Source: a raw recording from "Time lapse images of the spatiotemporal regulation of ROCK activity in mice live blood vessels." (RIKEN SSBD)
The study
Subcutaneous arterioles of living mice were imaged by two-photon microscopy before and after focal laser ablation. Mice carried FRET biosensors (ROCK, ERK or PKA) or a smooth-muscle calcium sensor; some were given fasudil, hexamethonium, atropine or PBS.

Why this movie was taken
It is one of several ablation recordings comparing hexamethonium (ganglionic nicotinic receptor blocker), atropine and control mice. This mouse had hexamethonium, presumably beforehand; dose unknown. Single panel, one optical plane, 0.349 µm/pixel, field 179 x 89 µm; 187 frames, 1.13 s apart, 0 to 211 s. Grey is the sum of two near-identical emission channels, probably a widely expressed FRET biosensor (label not recorded); it shows structure, not enzyme activity. Frames 1-25 are baseline; 26-37 are black (no images); ablation is inferred to fall in this pause, and imaging resumes at frame 38 (42 s). The saved target, presumably the ablation site, is 49% across, 36% down. Oblique streaks in the lumen are probably blood cells moving during the scan. About 51% of raw pixels are saturated; frames are two-frame means, smoothed, fixed contrast (gamma 0.7), without motion or focus correction, so shifts are possible.

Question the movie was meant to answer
What, if anything, changes in the arteriole after focal laser ablation in a hexamethonium-treated mouse, where and over what time?

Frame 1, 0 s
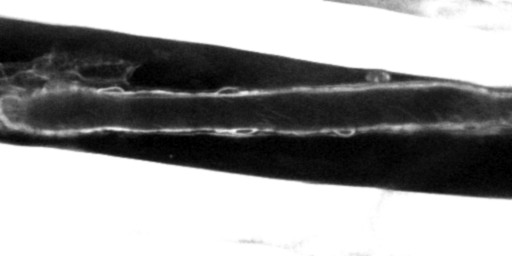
This arteriole is a narrow muscular tube that sets how much blood reaches the tissue beyond it. Its endothelium faces the blood, and smooth muscle wrapped around it sets the calibre. In arterioles generally, calcium-activated myosin light-chain kinase drives contraction, while ROCK sustains it by restraining myosin phosphatase. Pressure, endothelial signals and sympathetic nerves adjust this tone.

Ablation will test how the vessel responds to a focal wall injury, targeted at the wall on one side near mid-segment. Hexamethonium should interrupt autonomic relay through ganglia, but it spares the muscle's own contractile machinery, local endothelial signalling and direct excitation of postganglionic nerve endings. A constriction here would therefore not require ganglionic transmission, provided the block is effective.

At baseline the arteriole is open, with a fairly even lumen about 12–13 µm wide and thin, continuous walls. Faint oblique streaks suggest that blood cells are moving through it. The lens-shaped, dim-centred profiles bulging outward are probably the nuclear regions of mural or adventitial cells, since endothelial nuclei usually bulge inward. Thin cell processes form a mesh beside one end, where the wall curves across the lumen, probably as the vessel leaves the plane. The saturated tissue flanking it may be skeletal muscle. One frame cannot reveal how much resting tone remains.

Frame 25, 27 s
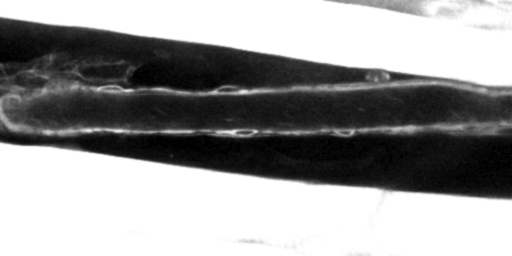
The arteriole holds a nearly steady calibre through the whole baseline. The mid-segment lumen remains about 12–13 µm wide, and the walls and their bulging cell bodies keep their places, with no constriction or rhythmic narrowing evident. Over these 27 s, the smooth muscle's contractile drive was probably balanced against blood pressure and dilator signals. Stable diameter alone cannot say whether tone is high or low, or whether hexamethonium has lowered it.

Blood is flowing, because the faint luminal streaks reappear in new positions from frame to frame. They give no reliable speed, but nearly all the tilted ones lean the same way, so flow is one-way; if each scan ran from the target wall's side toward the opposite wall, it runs from the mesh end to the far end. The wall beside the target becomes slightly wavier, the narrowest stretch beside it widens by no more than about 1 µm, and the curved end wall looks sharper by 27 s. A slight shift in the optical plane could produce these changes, so I would not call them a change in tone.

This is the last view before the imaging pause, making it the vessel's own reference: any later narrowing should be judged against this intact wall and open lumen.

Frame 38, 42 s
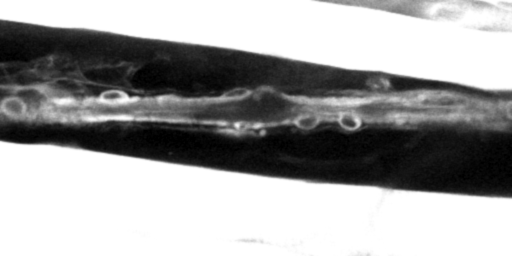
The arteriole has constricted strongly along nearly the whole visible segment, so the injury response spreads well beyond the wound. Away from the target, the walls have closed from about 12–13 µm to roughly 5–6 µm, and the lumen is hard to discern toward one end. The flanking tissue keeps its borders, so this is not simple drift, although the plane may now graze the folded wall. Shortening muscle probably thickens the wall and rounds its flat nuclear profiles, while a thin outer layer stays behind.

Beside the target, the wall instead bulges outward around a lumen still about 13 µm wide, probably because damaged muscle there cannot contract. Bright material opposite the wound lies between the retracted muscle and the outer layer, and may belong to an outer cell left behind there.

The onset fell within the 15 s gap. Calcium entry and depolarization spreading through gap junctions are likely triggers, possibly with ROCK support; in rat mesenteric arteries, muscle gap junctions carry such calcium-linked constriction along the vessel (PMC6169741). If hexamethonium was effective, ganglionic relay was not required. Flow cannot be judged.

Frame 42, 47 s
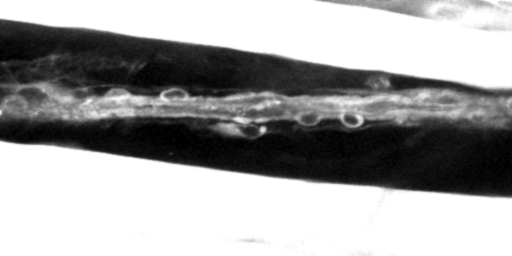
The arteriole tightens further, and the wider pocket beside the target largely disappears: within about a second its outward bulge flattens, and the vessel's outer width there falls from roughly 14 to 9–10 µm. The rest of the segment closes by another 1–2 µm in outer width, most of it in that same second, so the muscle was still shortening when imaging resumed. By 47 s, wall-like streaks and bright granules occupy the former open space. Surviving muscle at the wound edge may be closing the pocket, or the pocket may be emptying as constriction on both sides limits inflow. Part of the change is probably a shift in plane, because a nuclear profile appears abruptly along the wall while the mesh and another nucleus fade, so closure of the lumen is not proven.

The granules could be folded endothelium, damaged membrane or adhering platelets; this signal cannot separate them. The bright material outside the opposite wall now resolves into a cell body with a dim nucleus, with one bright bead beside it. After this first tightening the narrow calibre persists without visible relaxation.

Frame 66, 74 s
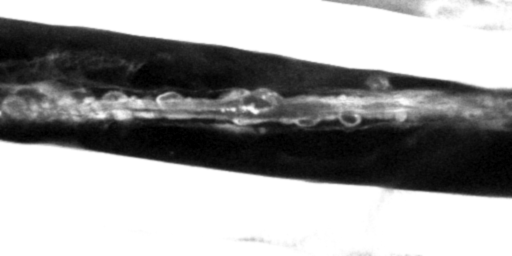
The arteriole keeps its constriction for another 27 s, with no visible relaxation, so the muscle is sustaining force rather than giving one brief twitch. From about 60 s, the wall on the mesh side of the wound breaks up into bright knobs along both edges, with only a thin dark line between them beside the wound. The knobs are probably shortened smooth muscle cells cut across their girth, bulging as they pull tight. In other arterioles, ROCK's restraint of myosin phosphatase helps hold such tone, but this signal cannot test that.

At the wound, the granules gather into a brighter patch by 56 s and then stay put, which favours adherent platelets or trapped damaged membrane over material carried in flow. Two rounded bodies rise along the target wall by 65–74 s, possibly swelling injured cells or neighbouring nuclei.

Slow focal drift probably contributes: the mesh sharpens then fades, and the cell body opposite the target disappears, so its loss is not evidence of death.

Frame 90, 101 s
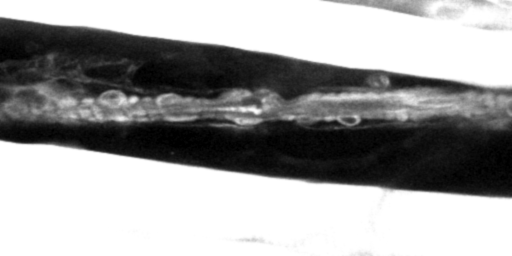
The arteriole remains constricted through 101 s, about a minute after imaging resumed, so contraction is still being maintained and no lumen reopens. The changes are slow and local. From about 83 s, the target wall dips inward just past the rounded bodies on the side away from the mesh, forming a waist whose outer width falls from about 9 to 7 µm. Surviving muscle at the wound border may be tightening there, where cut or dead neighbours no longer share the load.

On the mesh side, meanwhile, the outer width creeps up from about 7.5 to 8.5 µm, which could be a first small loss of muscle force. Beyond the waist, the wall also swells slightly outward and its edge becomes finely scalloped, probably adjacent muscle cells seen end-on. The knobbed pattern thus now appears on both sides of the wound. These slight broadenings could be a new plane through folded wall; they do not show reopening.

The granules stay lodged at the wound but line up into a compact streak along the vessel axis, as though squeezed in the narrowed lumen. The mesh sharpening again and nuclear profiles changing nearby suggest that slow focal drift contributes.

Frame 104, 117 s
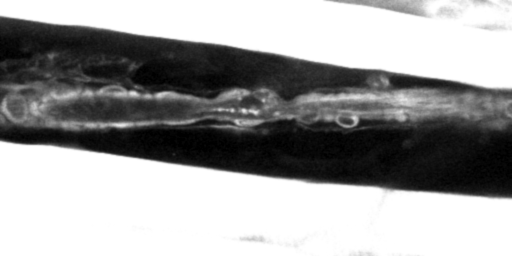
The arteriole stays constricted until about 115 s, although the mesh side goes on broadening slowly, to about 9 µm in outer width by 112 s. Then, within about 2 s, this segment opens to a lumen roughly 7–8 µm wide, still well short of its 12–13 µm baseline. The wall spreads to both sides, its bright knobs smooth into a thin, continuous layer and a rounded nuclear profile flattens, as expected if shortened muscle is stretched. The mesh and flanking tissue barely move, so a change of plane is unlikely to explain it.

Blood pressure probably forced this segment open as its muscle began to yield. Once a nearly closed vessel starts to widen, holding the same pressure takes more wall tension, so it can give way abruptly; arteriolar closure and reopening are described as a threshold event of this kind (PMC12941644). Coordinated active relaxation is possible, but would usually be slower.

The new lumen tapers to a stop at the wound, where granules remain lodged in a looser beaded row. The waist and far segment stay narrow, so pressure may be blocked there. The mesh side is probably upstream, as the baseline streaks hinted, but through-flow remains unproven.

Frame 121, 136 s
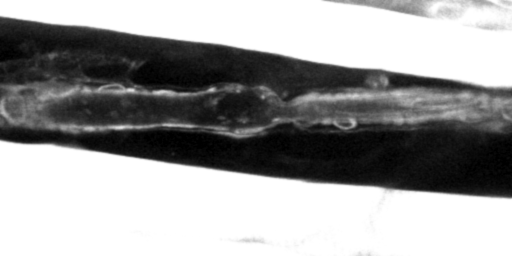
The arteriole's reopening advances from the mesh side into the wound, then stops at the waist. By 120 s the compact row of granules separates as a dark pocket opens around it. The neck leading into the pocket spreads more gradually, from about 5 µm at 120 s to 9–10 µm by 130 s, after which widening slows. By 136 s the pocket is about 12–13 µm wide and continuous with a mesh-side lumen of roughly 10 µm.

Injured muscle probably offers little resistance here, so pressure can distend it. The opposite wall moves out toward the thin outer layer it had pulled away from, supporting real dilation. Intact muscle at the waist and beyond still holds the far segment narrow, so relaxation is regional.

Faint particles in the mesh-side lumen drift toward the wound at about 2–3 µm/s. Blood is therefore filling the segment from the mesh side, which makes that side upstream, but so slowly that little can be leaving; the frames show no clear passage through the waist. Some granules remain near the wound wall while a changing, branched clump appears at the pocket's entrance. This suggests tethered platelets or membrane remnants, although their identity is unproven.

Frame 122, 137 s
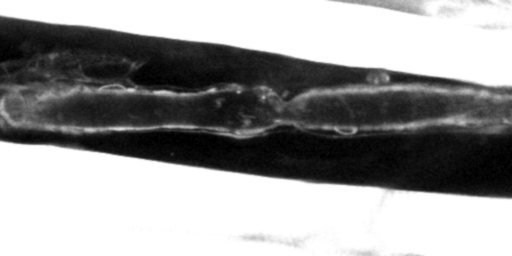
The far segment, beyond the waist, now reopens within about 1 s. Its walls part from a faint slit to a lumen roughly 10 µm wide, tapering toward the far end. The wall's nuclear profile flattens and moves outward, narrowing the gap to the thin outer layer, while the rounded cell outside the target-side wall is nudged away by about 1 µm. The flanking tissue barely moves, so true dilation fits better than refocusing.

This step resembles the mesh-side reopening about 20 s earlier: muscle force probably waned until pressure exceeded what the wall could hold. The staggered timing argues against one synchronous relaxation of the whole vessel.

The waist remains pinched to a dim channel about 3 µm wide, so a local ring of contracted muscle or injured wall probably still resists stretch. Pressure could have reached the far segment through this channel, through a passage outside this plane, or from its other end. The clump at the pocket's entrance has shrunk to a smaller knot, and granules remain near the opposite wall, but passage through the waist remains unproven.

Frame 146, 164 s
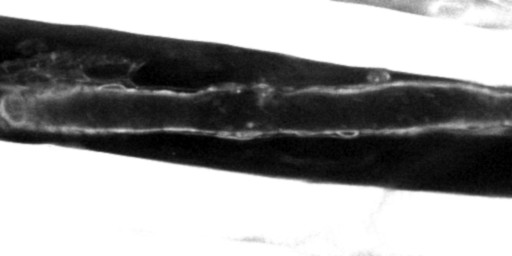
The arteriole has reopened along the whole visible segment, so the constriction was reversible. The waist gives way last, just behind the far segment: its lumen jumps from about 3 to 8 µm by 138 s and reaches about 11 µm by 142–144 s as both walls move outward, the target-side wall more. By 164 s one continuous lumen crosses the wound, about 10–11 µm wide at the mesh-side neck and 11–14 µm elsewhere, close to baseline. Such quick release argues against a permanently stiff, scarred wall. The waist was probably a ring of contracted muscle that yielded as its force waned and pressure stretched it. The target wall just beyond keeps a shallow inward bend.

Luminal particles now drift from the mesh side toward the far end on both sides of the former waist, at about 1–4 µm/s until about 155 s, crowding the wound at 155 s and lying across the waist at 160 s. Blood is therefore passing through, with the mesh side upstream. By about 162 s particles can no longer be matched from one frame to the next, as at baseline, so flow has probably sped up. Material still hangs from the target wall, probably adherent platelets or damaged membrane, but does not block the lumen in this plane. Recovery of diameter does not show that the injured wall has healed.

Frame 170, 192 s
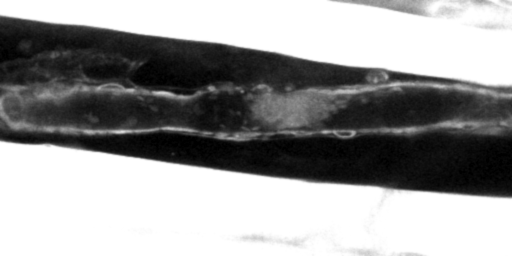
The wound now builds a platelet plug, almost certainly from blood delivered by the reopened lumen. From the small tuft on the target wall at 169 s, a granular mass fills about half the lumen by 174 s, leaves only a narrow gap at the opposite wall by 180–185 s and closes it by about 187–189 s. Growth from the injury outward fits platelets binding exposed wall matrix, then recruiting one another. In a ubiquitous-reporter mouse, platelets and many white cells fluoresce while red cells barely do (PMC8037568), which also fits a bright platelet mass. This makes platelets the likelier identity for the earlier tethered material, although fibrin cannot be assessed.

The plug's tail extends past the former waist, downstream of the wound. By 192 s its texture is smoother and its mesh-side edge has shifted about 3–4 µm toward the far end, probably through packing and pressure. In the last frames, small bodies on the mesh side, probably platelets and perhaps some white cells, appear distinct rather than streaked, so flow there has probably slowed; complete occlusion is unproven in one plane.

The vessel wall stays mostly open, narrowing by about 1 µm at the mesh-side neck. The obstruction is therefore now mainly a clot rather than muscle contraction.

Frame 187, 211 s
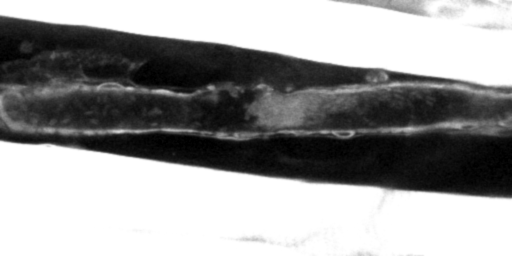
The platelet plug now holds its place and remodels, while the arteriole wall around it stays open. Its mesh-side edge stays put and still spans the lumen, but late on the dense core shortens toward the wound, losing about 7 µm at its far edge, as the far side alternates between loose granules and a smoother, dimmer tail. Arterial thrombi are often described as a packed core under a looser shell that can shrink after rapid growth (PMC13004377), which this resembles. Particles scattered beyond it, often along the target-side wall, are probably shed platelets, so the plug may leak.

The small bodies on the mesh side, about 1–3 µm long, creep toward the plug at about 2 µm/s and are numerous by 211 s. Their size and brightness fit platelets better than red cells. Such slow but steady forward drift means flow is nearly stopped, though some blood may still seep through the plug or out of this plane. The mesh-side neck narrows slightly, to about 9 µm near 200 s, then widens to 10–10.5 µm by 211 s, still below its baseline; muscle there may still be adjusting its tone.

This mouse therefore constricted, relaxed within minutes, then clotted. Hexamethonium did not abolish constriction; whether it shortened it needs the controls.

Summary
This arteriole matches its calibre to need by balancing smooth-muscle force against blood pressure. At baseline (0–27 s) the lumen held nearly steady at 12–13 µm. When imaging resumed at 42 s, the muscle had constricted nearly the whole visible segment and tightened further over the next seconds, while the wall at the target bulged, probably because damaged muscle could not contract. That pocket largely disappeared by 47 s, partly perhaps through a focal shift. The constriction then lasted about 70 s, with granules lodged at the wound.

The muscle yielded in stages: the mesh side at about 115–117 s, the wound at 119–130 s, the far segment at about 137 s and the pinched waist just after it, at 138–144 s. Pressure probably snapped the mesh-side and far segments open as muscle force waned. Blood first crept from the mesh side toward the far end at a few µm/s, so the mesh side is upstream; by 164 s the lumen was near baseline and flow had probably sped up. A probable platelet plug then grew from the injured wall, spanned the lumen in this plane by about 187–189 s, slowed the blood behind it to about 2 µm/s, and held its place while remodelling to 211 s.

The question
The movie answers what changed, where and when fairly clearly, but answers the hexamethonium question only partly. The arteriole constricted along nearly the whole visible segment between the last baseline image (27 s) and 42 s, so onset was missed. Constriction persisted through the 47–101 s frames, reopened regionally at 115–146 s and was nearly gone by 164 s; a plug followed at 169–211 s. If the block was effective, ganglionic relay was not needed for constriction, but direct nerve-ending excitation, muscle calcium entry and gap-junction spread all remain possible. Two control recordings of the same dataset also constricted: one narrowed only near the wound and mostly recovered there within about 40 s of imaging resuming, while in the other one side reopened within about 30 s and the other only after about 60 s. Two further hexamethonium recordings ranged from flanks reopening within about 20 s to one side still closed at the end, over 90 s later. With such overlap, different vessels and no confirmed block, these few recordings cannot show whether hexamethonium changed the strength or duration. ROCK activity cannot be read from this signal.

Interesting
1. The segments reopened abruptly and one after another, over 1–2 s on the mesh side and far segment. This could be mechanical instability as muscle force declines, rather than coordinated active relaxation. The mesh side's outer width crept from about 7.5 to 9 µm over the 30 s before it opened, as fading force would predict, but the far segment showed little such creep and focal drift could contribute. I am moderately confident. Smooth-muscle calcium imaging during controlled changes in pressure would test it: force should fade gradually before the sudden opening.

2. The lumen-spanning plug formed only after the wound reopened. Constriction may first limit bleeding while also limiting platelet delivery, with returning flow then feeding the clot. In one control whose lumen stayed open at the wound, a similar mass grew within about 20 s of imaging resuming, which fits. The order is clear in this plane; platelet identity is likely, and causation is a guess. Labelled platelets and a plasma dye, with constriction shortened or prolonged, would test it.

3. The waist, at the wound border away from the mesh, released last. Muscle there may have had prolonged calcium entry or ROCK activity, or damaged wall may have resisted stretch. A pinch beside the wound also outlasted the flanks in a control and in another hexamethonium recording, so it is probably not an effect of the drug. My confidence in a cause is low. Calcium or ROCK FRET imaging in volumes, with and without fasudil, would help separate these.

